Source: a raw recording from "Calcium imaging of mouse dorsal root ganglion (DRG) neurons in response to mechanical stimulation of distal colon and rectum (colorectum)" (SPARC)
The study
The authors image whole mouse DRGs ex vivo, still connected to the colorectum, while stimulating it mechanically (distension, mucosal shear) and chemically, to characterise colorectal sensory neurons and locate them across spinal levels.

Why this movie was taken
One of many recordings across ganglia, mice and stimuli; not chosen for what it shows. L6 DRG, female, 18.5 weeks, zymosan group (not explained in the record). The file name indicates mucosal shear (fluid flow along the colorectal lining); "Lyr2" is unexplained, perhaps a focal layer. VGLUT2 sensory neurons express GCaMP6f (brighter when calcium rises); few serve the colon. Widefield. Top: fluorescence as deposited, reduced in size. Bottom: same field, aligned, each spot's rise over baseline relative to its surroundings (black none, white 4%), lightly smoothed; it hides field-wide changes, and focus shifts, movement or debris can light it up; rings or crescents on tissue shifts are probably dust. 175 frames, about 35 s (timed from this mouse's other recordings), one in 12 of 2100 kept, so brief events can be missed. Onset times and scale not recorded.

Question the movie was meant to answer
Do any neurons in this ganglion change calcium during colorectal mucosal shear, and if so which and when?

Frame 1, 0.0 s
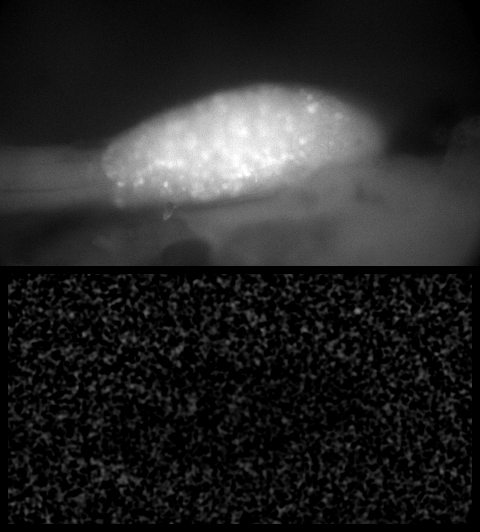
This is an L6 dorsal root ganglion, a capsule packed with sensory cell bodies and still wired to the colorectum. Each neuron is pseudounipolar: one branch of its axon runs to a peripheral target and the other to the spinal cord. In mice, L6 afferents reach the colorectum mainly through the pelvic nerve. Shear along the lining should deform mucosal endings, open mechanosensitive channels and trigger spikes. When spikes invade the soma, voltage-gated calcium channels open and GCaMP6f brightens, typically within a fraction of a second, then fades over about a second or more once firing stops. Because few neurons here serve the colon, any response should be sparse, and most cells, serving skin, muscle or other viscera, should stay silent. In other work zymosan inflames the colon and can sensitise its afferents, but its role here is unstated.

At this moment no neuron stands out as active. Round somata glow through the ganglion, most distinctly along one long margin and near one end, while a pale nerve trunk or root leaves the other end. That glow reflects resting calcium, GCaMP6f level and light from deeper cells, so a bright cell is not necessarily a firing one. The rise-over-baseline map shows only noise-like speckle, no stronger over the ganglion than outside it.

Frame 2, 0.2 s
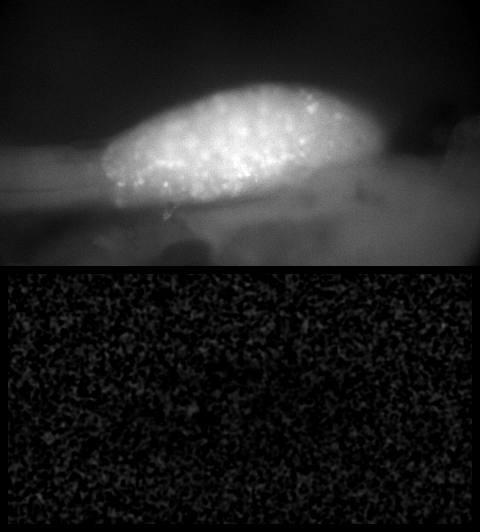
The ganglion stays quiet over this fifth of a second: no soma brightens in the fluorescence view, and the rise-over-baseline map is mostly speckle, fainter than before over neurons, nerve trunk and empty bath alike. Because that dimming includes areas with no cells, it reflects lower image noise and not neurons shedding calcium.

A neuron that had begun a burst of spikes would probably show by now as a compact, soma-sized spot, since GCaMP6f rises within a fraction of a second. The one thing standing slightly above the speckle is a faint patch in the ganglion's interior, toward the nerve-trunk end, at well under 1% over baseline. It does not grow from the first frame, so it is not an onset. No colorectal afferent in focus is detectably firing. Either the shear has not started, or it is not yet driving these cells; with onset unrecorded, the frames cannot separate the two. A lone spike in a deep or blurred soma could also fall below detection.

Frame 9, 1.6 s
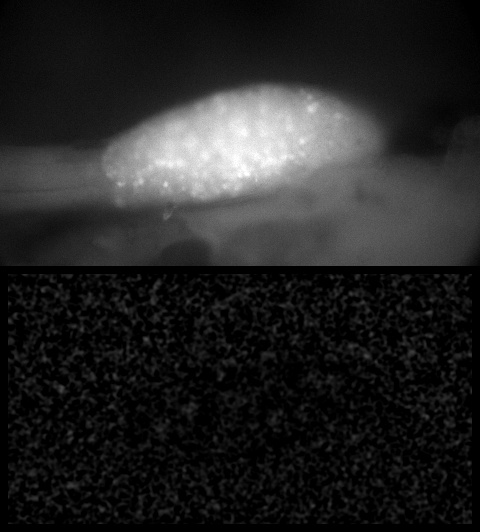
Over these 1.4 s no neuron clearly begins to respond. No soma brightens visibly in the fluorescence view, and most of the rise-over-baseline signal is flicker that changes place from frame to frame.

The faint, flattened patch in the ganglion's interior, toward the nerve-trunk end, stays put over a blurred cell body at about 0.6% and neither climbs nor clearly fades. A fresh burst of spikes should instead give a fast GCaMP6f rise and a decay. In another recording of this ganglion in the same focal layer, probably made during distension, the same flattened patch lies at the same place as one arc of a ring, and it switches on and off in abrupt steps together with a neighbouring ring. Separate neurons would not share those steps, so the patch is most likely dust in the light path showing against tissue that sits slightly off its baseline position, and not calcium in a neuron.

Any shear under way is therefore not yet recruiting a detectable colorectal afferent.

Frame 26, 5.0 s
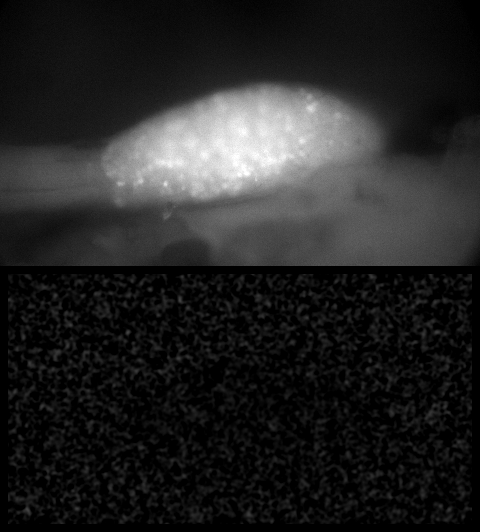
The ganglion still gives no clear response, and the flattened interior patch now behaves like an optical artefact. It stays at about 0.5 to 0.8% until 4.8 s, then drops into the speckle around 5.0 s, just as the whole field shifts slightly. Calcium pumped out of a soma after a burst should instead decay smoothly, without regard to tissue position. Together with its ring-like behaviour in the same-layer recording, this abrupt loss points to dust against moving tissue.

A different change is more interesting. One brighter soma beside that patch, deeper in the ganglion, gains about 1% relative to its surroundings over these 3.4 s. It is too slight to see by eye and only begins to rise above its own baseline near the end. This is much slower than the sub-second GCaMP6f rise expected from a burst; gradually rising calcium from low-rate firing is possible, but so is a slow focus change. The other neurons show no sustained rise, and with no known onset nothing here can be tied to shear.

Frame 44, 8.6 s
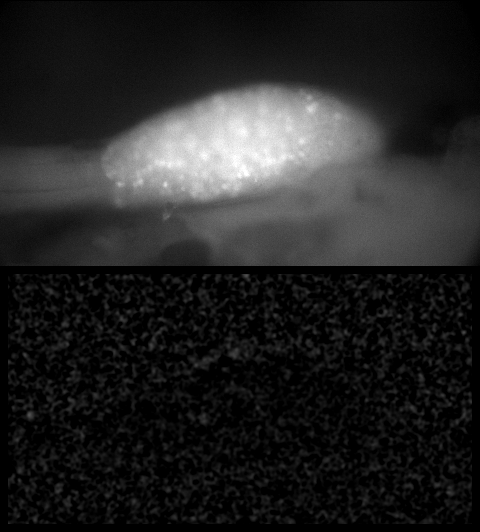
No neuron gives a clear response over these 3.6 s, but a weak signal emerges in the ganglion's interior toward the nerve trunk. It does not lie where the earlier flattened patch was: it is centred about one soma diameter away, on a single brighter soma. It continues a slow climb, gaining roughly a further 0.7% relative to its surroundings, and is just discernible in the rise-over-baseline map by 7.4 s. Because it is confined to one cell and does not disappear when the field shifts at 5 s, it is a better candidate for neuronal calcium than that patch. A burst of spikes should still rise far faster, so slowly increasing low-rate firing or a small focus drift at this cell are the main readings. No brightening is visible by eye in the fluorescence view.

By 8.0 to 8.6 s a faint band traces the ganglion's outer margin opposite the row of sharp somata. Neurons firing independently would not be expected to outline the capsule, and the whole field shifts again at about 8.4 s, so the ganglion has probably moved or changed focus slightly. A dot at the nerve trunk's edge, distinct only at 8.6 s, is not evidence of axonal activity. Shear-driven firing remains unproven.

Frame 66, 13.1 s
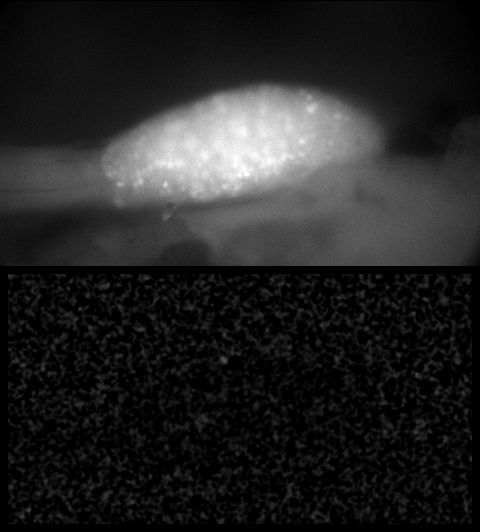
No neuron begins a convincing response, but the single interior soma reaches its highest level here. It is most compact at 9.5 to 10.1 s, about 0.9% over baseline in the map and some 2% above its own relative brightness in the first second, then declines slowly, still just visible at 13.1 s. Over the same period the band along the outer margin breaks up, leaving little by 10.1 s, so whole-ganglion motion does not readily explain a change confined to one cell. A neuron with slowly changing calcium is plausible, though climbing for most of ten seconds does not fit a burst, and a local focus change remains possible.

The dot at the nerve trunk is gone by 9.5 s. A new compact spot appears on the outer margin from about 12.3 s and is strongest at 12.7 to 13.1 s, about 1% over baseline. Its site had been dimming until about 8.6 s and then recovers over several seconds, most steeply between about 11 and 13 s. That is slow for a spike burst, and slight movement at this steep edge readily makes false signal. Any shear under way still recruits no convincing afferent.

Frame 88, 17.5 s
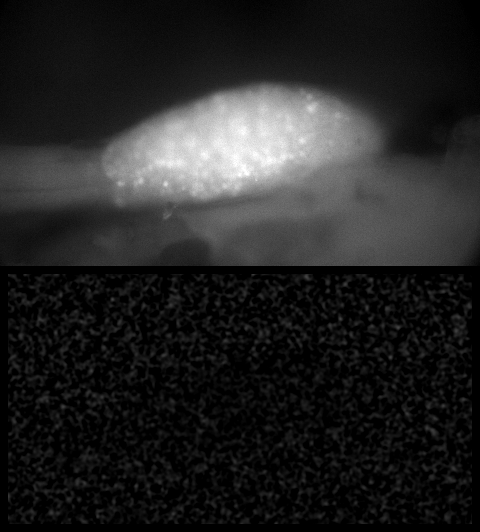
The ganglion is still without a convincing afferent response, and by 17.5 s no soma stands out from the speckle. The spot on the outer margin is the most distinct local signal: it stays compact through 13.9 and 14.9 s, is still clear at 15.1 s and broader near 16 s, then sinks into the speckle by 17.5 s. A slow fade over about four seconds could be calcium cleared by pumps and buffers after firing, but it is slower than the decay expected after a short burst.

That reading remains tentative. The spot peaks at only about 1% in the map, its centre slides slightly inward from the capsule while it lasts, and it is tighter than the blurred somata nearby. A speck or a slight movement at the capsule edge is at least as likely as a neuron.

The interior soma continues its slow decline to a doubtful trace in the map. A gradual fall fits calcium easing back or focus drifting, and does not show firing stopping at any moment. The rest of the population shows no detectable recruitment by shear.

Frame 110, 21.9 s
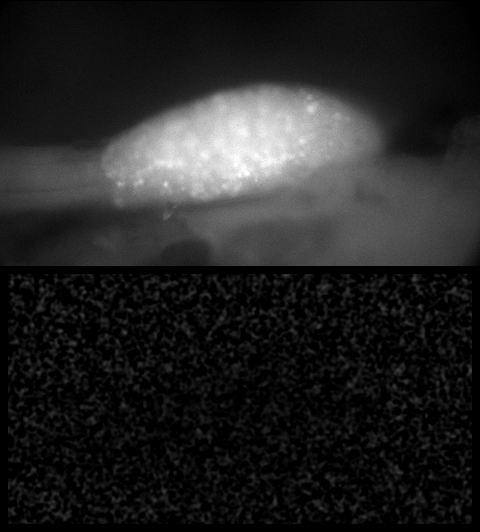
The ganglion shows no new response over these 4.4 s, with no soma visibly brightening in the fluorescence view and no new compact spot in the rise-over-baseline map. The outer-margin site, already within the speckle, settles back to its surroundings by about 19 s and does not flare again. The single interior soma only continues its slow decline, with no second rise. If either is a neuron, it shows no detectable repeat here. The slightly stronger streaks at 21.1 and 21.9 s lie mainly over the bath beyond the capsule, where there are no somata, and do not persist.

The speckle is weaker over the bright ganglion than over the bath, so sustained firing in a well-focused neuron should have been noticeable. A small rise in a deep cell could still be diluted by out-of-focus light, and a very brief one could fall between frames. The silence therefore argues against strong, sustained recruitment of in-focus afferents, but cannot show whether shear is absent, too weak or acting on endings whose somata lie elsewhere.

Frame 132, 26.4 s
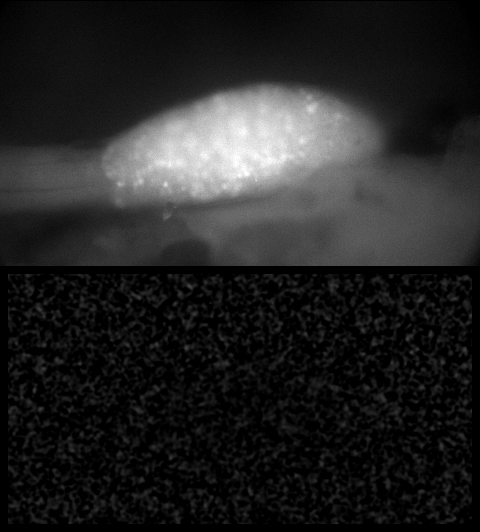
The ganglion remains silent: no soma brightens from 21.9 to 26.4 s, and the outer-margin spot does not return. The interior soma drifts slightly lower without any transient. Slightly stronger flecks at 24.9 and 25.5 s lie beyond the ganglion's far end, outside the cell bodies, and do not hold one position, so they do not indicate a firing neuron.

This makes at least seven seconds without a new detectable response. In earlier L6 recordings one spike raised somatic GCaMP6f by more than 3% [PMC6513768], a rise that would stand well clear of the noise in a focused cell if sampled near its peak. An afferent firing throughout a continuing stimulus should keep its GCaMP6f raised across several frames, and no focused cell does this. Mucosal afferents, however, typically answer light stroking with only a brief burst [PMC6288476], so firing at flow onset could have ended before now or fallen between frames. The silence also fits shear being absent or too weak.

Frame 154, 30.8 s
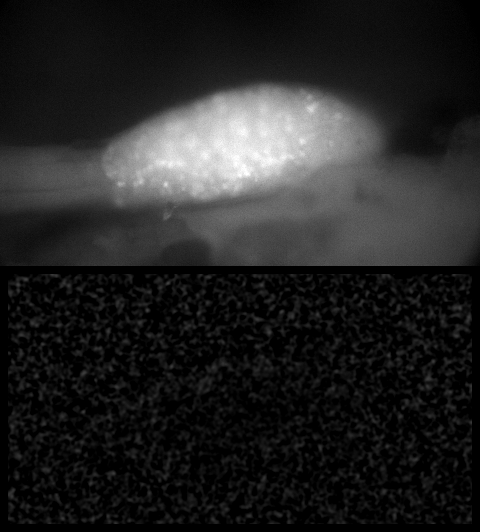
The ganglion's neurons remain without a detectable calcium response from 26.4 to 30.8 s. No soma brightens in the fluorescence view, and neither the interior soma nor the compact outer-margin spot shows a new rise, extending the silence to nearly 12 s.

The only hint of structure is a faint, broken band near the outer margin, most noticeable around 27.2 to 28.6 s and again as diffuse patches at 30.8 s. It is barely above the speckle and follows the capsule's curve rather than filling a soma. It appears as the whole field, nerve trunk and underlying tissue included, shifts slightly at about 27 s, so movement or a focus change explains it better than several neighbouring neurons firing together. A brief streak at 27.8 s lies beyond the ganglion's far end and does not persist.

Had shear strongly and repeatedly driven an in-focus afferent here, its GCaMP6f should have stayed up over several frames. Weak, deep or very brief firing remains possible.

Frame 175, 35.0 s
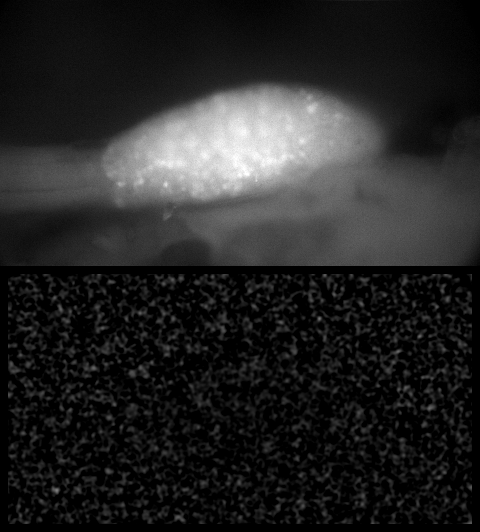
The recording ends with no L6 neuron showing a convincing calcium response: from 30.8 to 35.0 s no soma brightens in the fluorescence view, and neither the interior soma nor the outer-margin spot shows a new rise. A diffuse trace lingers inside the outer margin, still visible near 34 s, but it stays barely above the speckle and never condenses into a soma, so slight movement or a focus change remains the likelier cause. The stronger flecks at 35.0 s appear over bath, nerve trunk and ganglion alike, which indicates noise and not a late recruitment of neurons.

Over about 35 s, then, only two weak candidates remain: one interior soma that brightened slowly to about 10 s and then declined, and the margin spot from about 12 to 17 s. Neither rose as fast as a spike burst should, and neither can be tied to shear without its onset. In another recording of this plane, probably during distension, two somata rose by about 10% and 4%; the same cells stay flat here, so GCaMP6f can report large transients in this layer. Colorectal afferents may be unresponsive, too deep, too briefly active, or absent from this focal plane.

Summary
L6 dorsal root ganglion neurons send one axon branch to the periphery and one to the spinal cord. Shear should open mechanosensitive channels in mucosal endings; spikes reaching the soma would then admit calcium and brighten GCaMP6f. Few somata here serve the colon, so responses should be sparse.

The ganglion showed no convincing response over 35 s. Its somata kept a steady, uneven glow, which reflects resting calcium, reporter level and out-of-focus light rather than firing. Three weak local signals appeared. A flattened interior patch, present from the first frames, vanished abruptly around 5.0 s as the field shifted; it is most likely dust. Beside it, a single brighter soma gained about 2% relative to its surroundings between 1 and 10 s, then declined slowly. A compact spot on the outer margin appeared at about 12.3 s, stayed clear to about 16 s and was lost by 17.5 s. Faint bands along that margin, near 8 s and from 27 s, accompany slight movement. No new signal arose afterwards.

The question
The movie answers this only partly. No neuron changes calcium convincingly, so strong, sustained firing in well-focused somata is unlikely. The frames at 21.9, 26.4 and 35.0 s show only speckle over the ganglion. The best candidates are the single interior soma (clearest at 8.0 to 10.1 s) and the margin spot (12.7 to 15.1 s). Both reach only about 1% over baseline in the map and rise over seconds, more slowly than a spike burst should. In earlier L6 recordings one spike raised GCaMP6f by more than 3% [PMC6513768]; a soma-sized rise of that size, sampled near its peak, would be detectable here. Two somata that rose by about 10% and 4% in another recording of this plane, probably during distension, stay flat in this one. Without the onset of shear, nothing can be tied to it. Deep, weak or very brief responses could be missed, because out-of-focus light dilutes them and only one frame in 12 is shown. Whether this ganglion contains shear-sensitive neurons therefore remains open.

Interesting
1. One interior soma brightens and declines over tens of seconds while nearly all other somata change far less. It could be a neuron whose calcium shifts slowly with low-rate firing, perhaps spontaneous. Confidence is low, since a local focus change could mimic it. The full 2100 frames, refocusing on that cell and blocking spikes with tetrodotoxin (some sensory neurons resist it) would test this.

2. The margin spot rises over about two seconds and fades over about four, as slow calcium entry and clearance might. Confidence is very low: it is tighter than nearby somata, slides slightly inward and sits on an edge prone to motion artefact. Repeated, time-stamped shear should reproduce it if it is an afferent, and a calcium-insensitive reference label would expose movement.

3. The earliest interior patch shows how easily optics can imitate a neuron. In the other recording of this layer it is part of a ring that switches in step with a neighbouring ring, which independent neurons would not do. I am fairly confident it is not calcium. Moving the sample while recording, or imaging an even fluorescent sheet, would show whether the rings stay with the optics.

